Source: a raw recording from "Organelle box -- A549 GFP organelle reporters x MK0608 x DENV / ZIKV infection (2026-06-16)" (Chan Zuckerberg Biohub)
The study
Live A549 human lung adenocarcinoma cells, each well carrying one GFP organelle marker and one mCherry virus reporter, are imaged with or without dengue or Zika virus, and with MK-0608 (an inhibitor of viral genome replication) or DMSO vehicle.

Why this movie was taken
It is one of 7 fields from well B4, uninfected with 30 µM MK-0608, a drug-only control; companion wells are uninfected with DMSO, and Zika-infected with either treatment. Top left: GFP-SEC61B (endoplasmic reticulum). Top right: label-free phase, one plane, reconstructed from brightfield. Bottom left: mCherry pAL17, a ZIKV translocation sensor; from general knowledge, such sensors are anchored in the endoplasmic reticulum and enter the nucleus once cut by viral protease. Bottom right: merge, GFP green, mCherry magenta. Spinning-disk confocal; 0.353 µm per pixel. Only 4 frames, at 0, 6, 12 and 18 h after the first, so events between them are unseen; the time of drug addition is not given. GFP is a maximum projection that may not span the cells' depth. Fluorescence has gamma 0.7 and fixed contrast; bright parts can saturate. Bleaching, drift and focus are uncorrected. Fields of a well may overlap and are not independent replicates.

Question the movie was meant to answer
How do the endoplasmic reticulum marker, the sensor and the cells look over 18 h with the drug but no virus?

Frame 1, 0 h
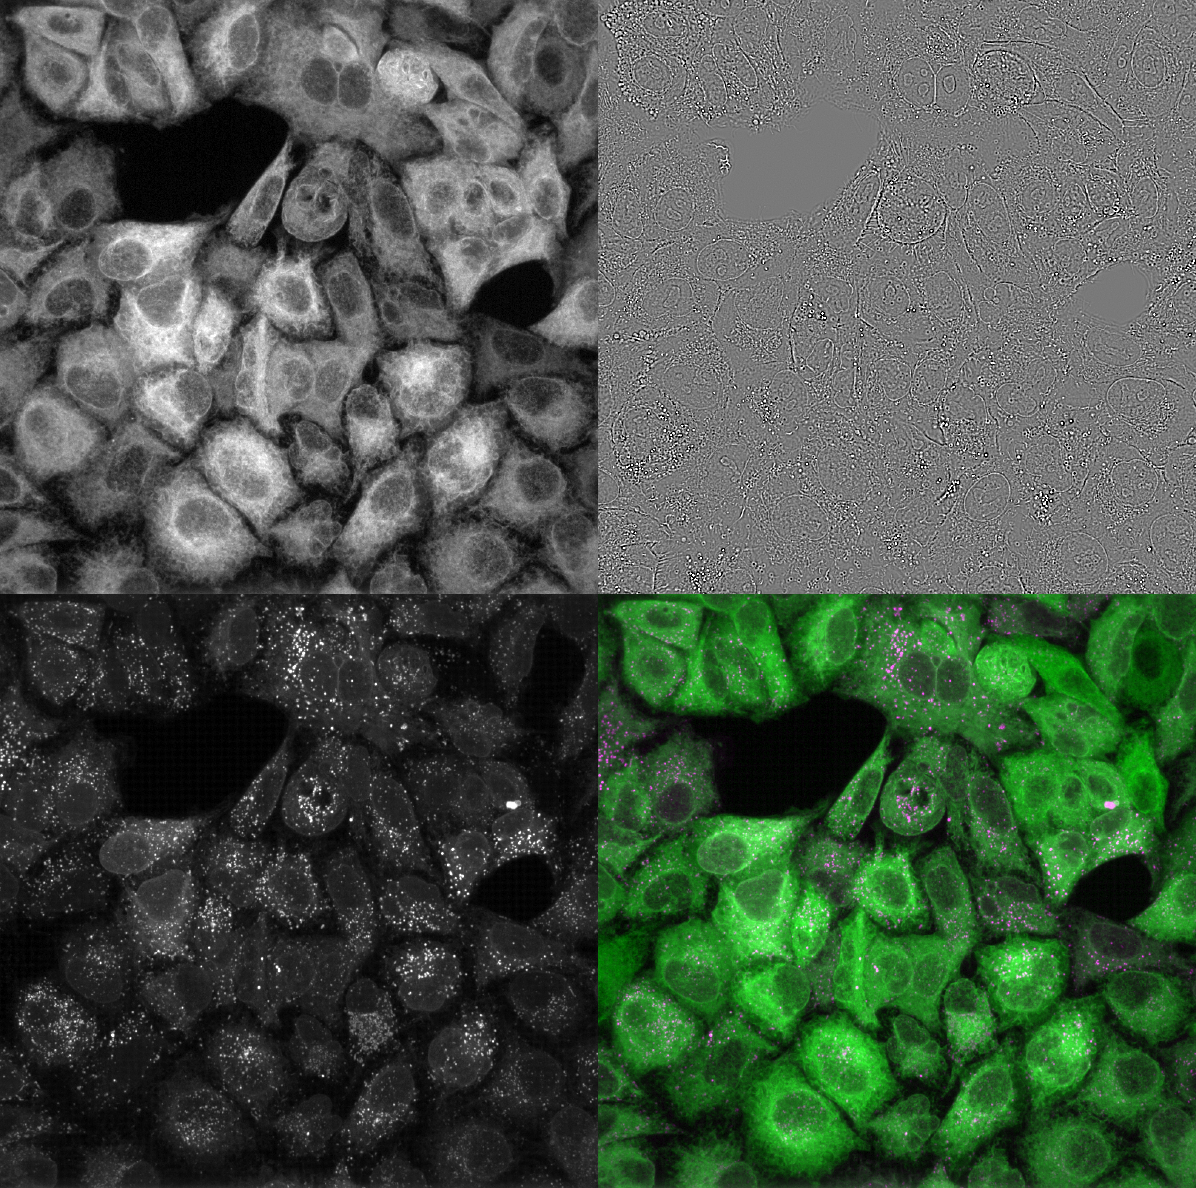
These A549 cells form a nearly closed epithelial sheet, and the experiment asks whether a drug aimed at virus disturbs them when no virus is present. SEC61B, a subunit of the channel through which new proteins enter the endoplasmic reticulum, marks that membrane network, which is continuous with the nuclear envelope. The sensor should stay tethered to the ER until viral protease cuts it and frees mCherry to enter the nucleus. MK-0608 is a nucleoside analogue that blocks the flavivirus RNA polymerase as its triphosphate [PMC4862633], so any change here would reflect drug, culture or imaging rather than infection.

At this first time point the ER looks intact: SEC61B fills the cytoplasm, densest around nuclei, and traces nuclear rims, with cell-to-cell brightness probably reflecting expression level. No nucleus is brightly filled with mCherry, as expected without protease, although many carry a faint diffuse signal. The sensor otherwise shows a weak reticular and nuclear-rim signal and many cytoplasmic puncta; these are perhaps lysosomes, where mCherry resists degradation, or aggregates, and no marker here decides. A few cells express SEC61B but no detectable sensor. Cells are mostly spread and flat around two cell-free gaps of about 1,800 and 400 µm². One large cell appears binucleate, with a rounded, mottled, SEC61B-bright cell beside it. Another rounded cell, near the larger gap, holds irregular cavities that exclude both markers; these could be vacuoles, or chromosomes displacing the ER in mitosis.

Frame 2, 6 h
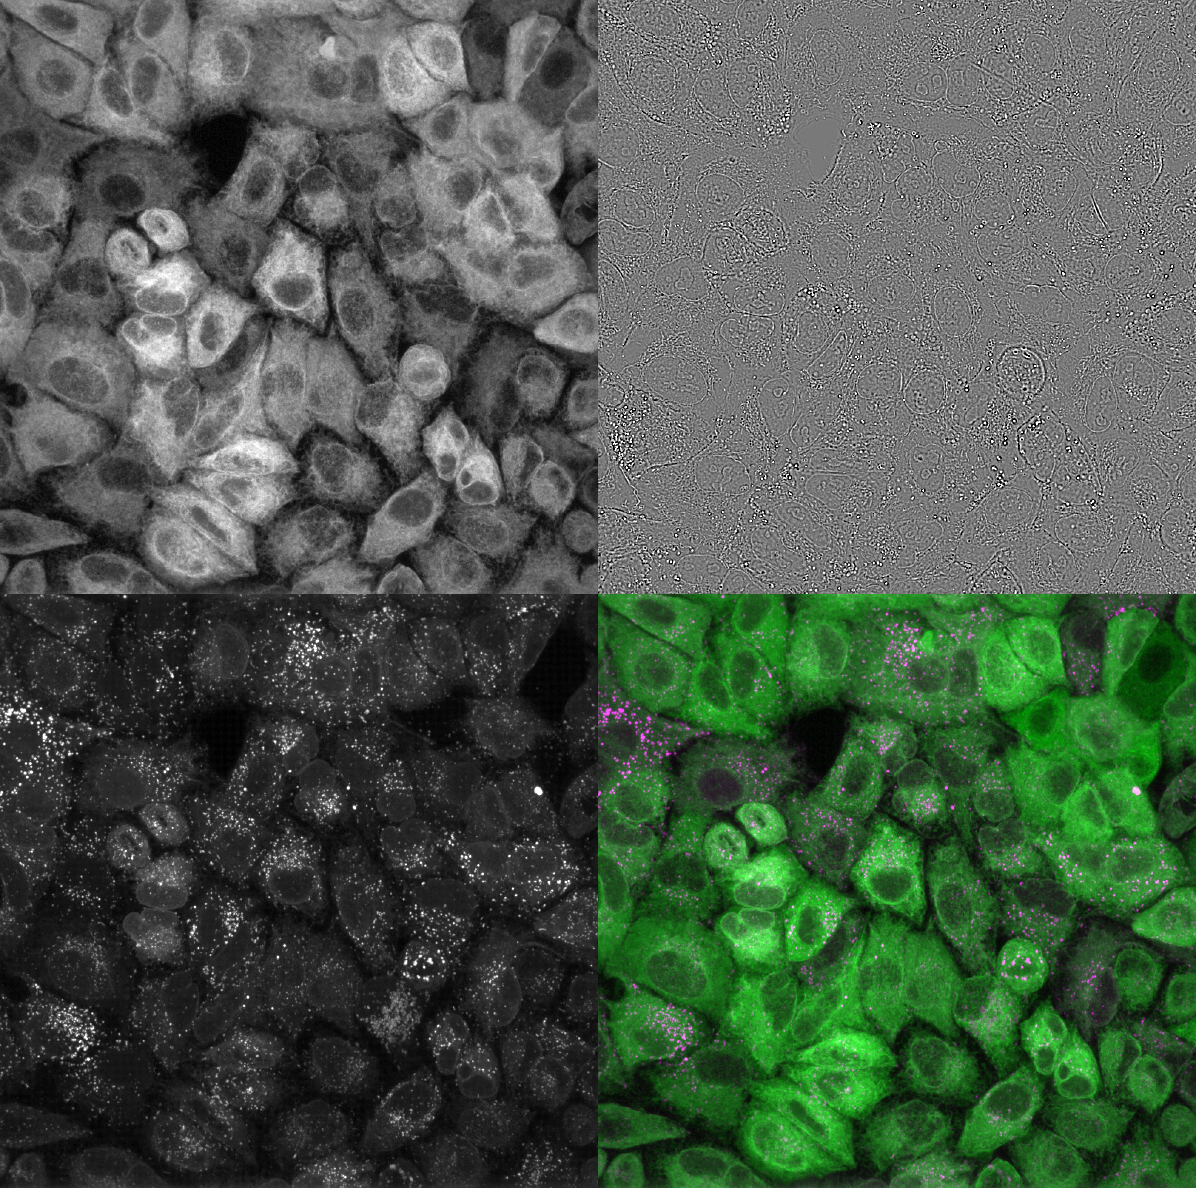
The sheet is closing its gaps while its cells keep dividing. Cells bordering the larger gap have spread or migrated inward, leaving about 290 µm², roughly a sixth of the original opening, and cells now cover the smaller one. Open space next to an epithelium generally promotes such movement, and division probably adds cells too. The rounded, mottled cell beside the binucleate cell has given way to two adjacent cells, and two large, SEC61B-bright neighbours now appear to be two side-by-side pairs. Two small, round neighbours, each with a slit that excludes SEC61B, are probably daughters in late mitosis, since the ER is kept off the chromosomes. Where another two SEC61B-bright cells lay, a compact bright pair now sits next to a rounded cell with coarse sensor puncta; one parent has probably divided while the other has rounded up. The binucleate cell stays undivided.

Elsewhere the ER keeps its cytoplasmic network and nuclear rims. The sensor remains reticular and punctate, and no nucleus fills brightly, so there is no sign of cleavage. Its overall signal in the cells is slightly higher, by about 14%, through accumulation or through cells packing more thickly. The cell with irregular cavities can no longer be identified; neighbouring cells with dense sensor puncta lie there, as they might if it had divided, but they cannot be traced to it. The drug evidently permits movement and probable division, but whether it slows either requires the DMSO wells.

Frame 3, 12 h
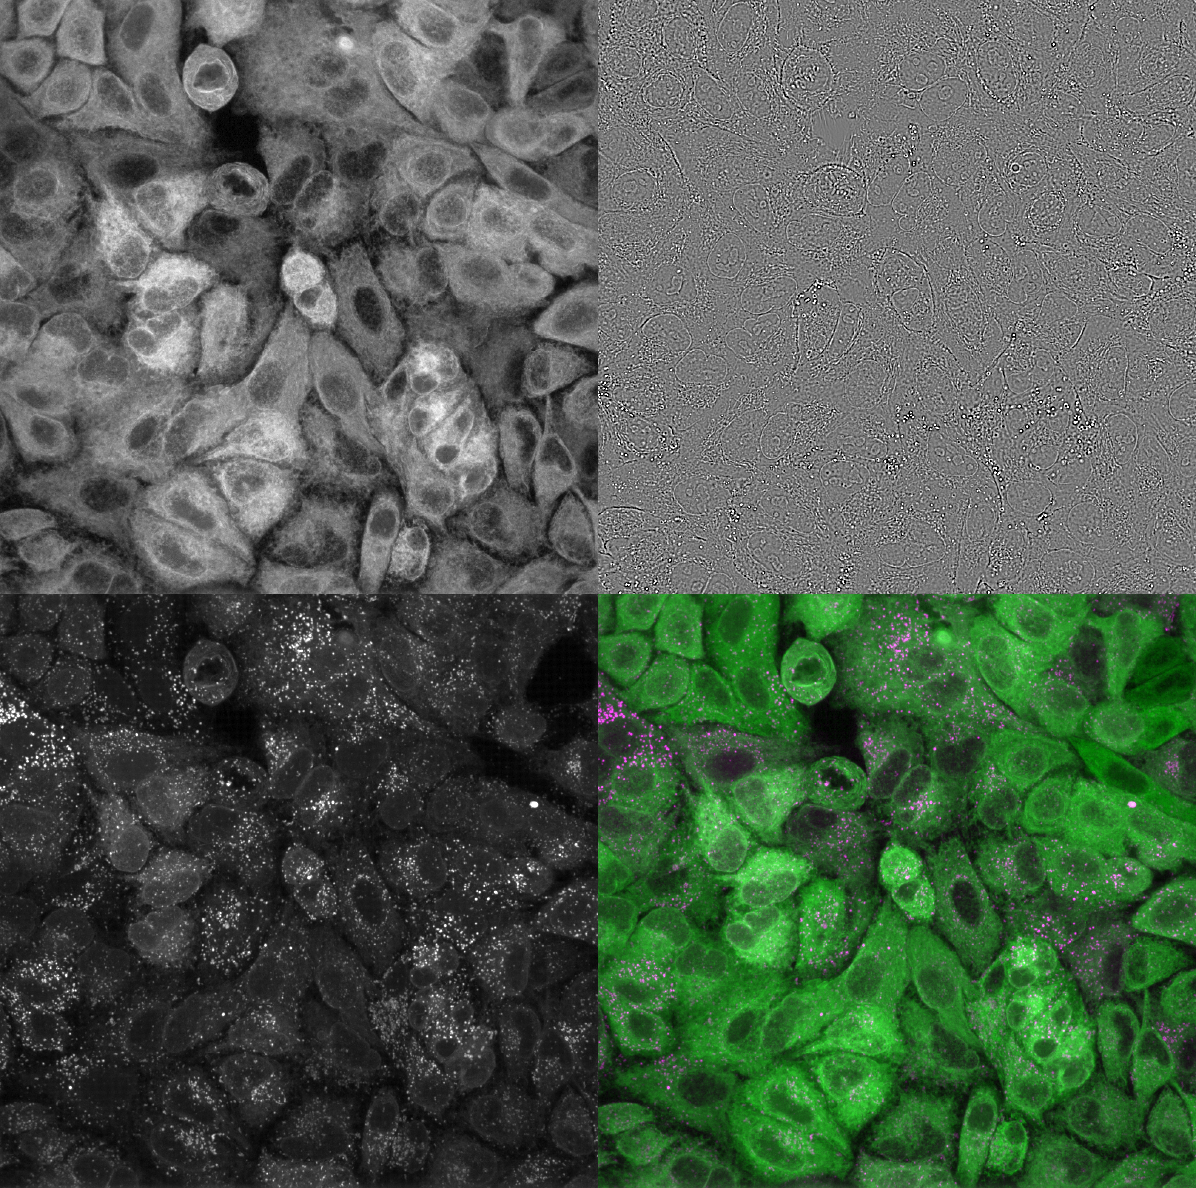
The sheet keeps proliferating, and one earlier inference is strengthened. The two small rounded neighbours have been replaced by two spread, SEC61B-bright cells with oval nuclei, as expected if they were daughters leaving mitosis and rebuilding nuclear envelopes. Two further divisions are probable: a SEC61B-bright cell near the gap has been replaced by a compact, bright pair, and a large sensor-negative cell has become two adjoining sensor-negative cells. Beside the shrinking gap, now about 190 µm², two newly rounded cells have peripheral ER around an irregular centre that excludes both SEC61B and sensor. Both are probably mitotic, with chromosomes excluding ER, although the more hollow one could be vacuolated or dying. The binucleate cell remains undivided.

The earlier compact pair, beside the punctate round cell, has become a crowded, SEC61B-bright cluster with several round ER-excluding compartments. Most are probably nuclei of overlapping cells: they hold the same diffuse mCherry as ordinary interphase nuclei here, whereas the centres of the rounded cells hold far less. The round cell is no longer distinct and may have joined the cluster, perhaps by dividing, so crowding explains this better than ER stress or vacuoles. Elsewhere, ER networks and nuclear rims persist, and the sensor stays punctate without bright nuclear filling, while its overall signal in the cells rises by about another 12%.

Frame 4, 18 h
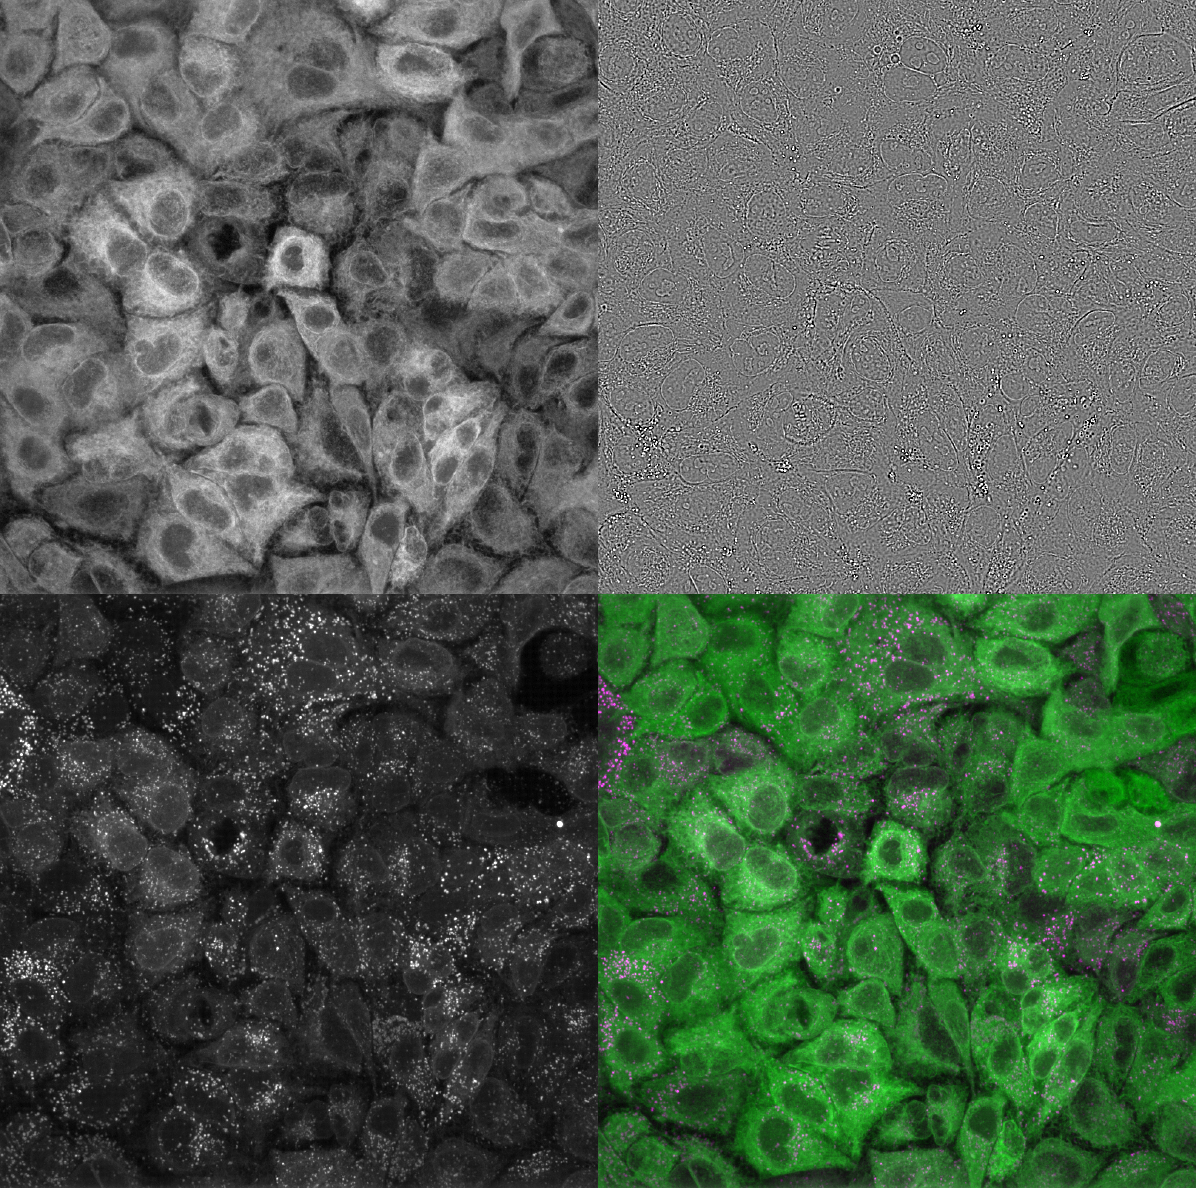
The epithelium has finished closing its larger gap, and proliferation appears to continue. The two rounded cells that bordered it are no longer rounded, and flat cells with distinct nuclear rims occupy that area. This fits mitotic exit and respreading, although 6 h sampling cannot trace each daughter or exclude loss of the more hollow cell. A weakly SEC61B-positive cell nearby now has an irregular centre free of both ER and diffuse sensor, ringed by sensor puncta, and another cell has a dark central slit; both are probably mitotic. An elongated cell without detectable sensor is replaced by two adjacent sensor-negative cells, probably its daughters, the second such pair in this sheet.

The crowded cluster has loosened into elongated cells with separate oval nuclei, which supports reading its compartments as overlapping nuclei. The binucleate cell persists. SEC61B networks remain intact, and the sensor stays mostly punctate, with only faint diffuse mCherry over nuclei. Its overall signal in the cells has levelled off, about a third above the start. Over 18 h, this field shows no obvious widespread ER disruption or sensor activation, but subtle drug effects require comparison with DMSO.

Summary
A549 cells form an epithelial sheet that spreads into open space and fills it by migration and division. SEC61B marks the ER, which runs into the nuclear envelope and is kept off chromosomes during mitosis. The sensor should stay on the ER unless viral protease cuts it.

At 0 h the ER was reticular with clear nuclear rims, the sensor was largely cytoplasmic and punctate, and two gaps, about 1,800 and 400 µm², broke the sheet. By 6 h cells had covered the smaller gap and reduced the larger to about 290 µm², and two small round neighbours were probably in late mitosis. By 12 h two spread cells with re-formed nuclear rims had replaced them, and two more cells had rounded beside the remaining gap. By 18 h that gap was closed, those rounded cells were gone, and other probable mitoses had appeared. A crowded, ER-bright cluster at 12 h, most of whose compartments were probably overlapping nuclei, had loosened by 18 h. One binucleate cell persisted throughout without dividing.

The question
Largely answered for gross effects. With drug and no virus, the ER kept its network and nuclear rims in all four frames. The sensor stayed mostly punctate, and no nucleus filled brightly. In a Zika-infected DMSO field shown at the same contrast, bright nuclear filling covered about 5% of the cell area at 12 h and 8% at 18 h; here it covered at most 0.1% in any frame. Cells closed their gaps (0 to 18 h) and probably divided in every interval, so the drug did not visibly cause widespread death or arrest.

Two uninfected DMSO fields looked alike: they too closed their gaps and held rounded and paired cells, sensor puncta and faint nuclear mCherry. Sensor signal per cell area rose by a third here and by 29 and 56% with DMSO, so the rise needs no drug. It did not occur in a sensor-negative cell followed to 12 h, so it is not background drift.

The movie cannot show that the drug has no effect. Brightness of the most SEC61B-rich areas (99th percentile) fell by 17 and 21% in two drug fields but by 5 and 1% with DMSO; two fields from one well each cannot separate drug from cell mix, spreading or focus. Division rate, migration and subtle ER changes need more fields and independent wells, and 6 h gaps could hide brief events or cell loss.

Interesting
1. Sensor puncta vary greatly between cells and are coarse in the binucleate cell and in cells at one edge. They could be lysosomes, reached by ER turnover, or aggregates. In other work mCherry was cut from a fusion with a lysosomal protein [PMC3931630]. The puncta are certain, their identity is not, and DMSO cells have them too. Test with LAMP1 or LysoTracker and bafilomycin.

2. Many interphase nuclei hold faint diffuse mCherry, in the binucleate cell more than the cytoplasm between puncta. GFP bleed-through is ruled out, because sensor-negative cells with comparable SEC61B are nearly dark. Low-level sensor leak into nuclei, or sensor in ER and nuclear membrane above and below them, remain possible. Another ER-anchored translocation sensor also showed background nuclear signal in resting cells, lower with confocal imaging [PMC11203561]. Confidence is high that the signal is there and low on its cause. Test with single-plane stacks and a cleavage-resistant sensor.

3. A few cells express SEC61B but no detectable sensor. One gave way to an adjacent sensor-negative pair between 6 and 12 h, and an elongated one did so between 12 and 18 h. Sensor loss or silencing may be inherited, leaving cells that cannot report infection. The lack of signal is clear, the lineage only probable. Test with faster imaging, sorting, and genomic PCR for the sensor.

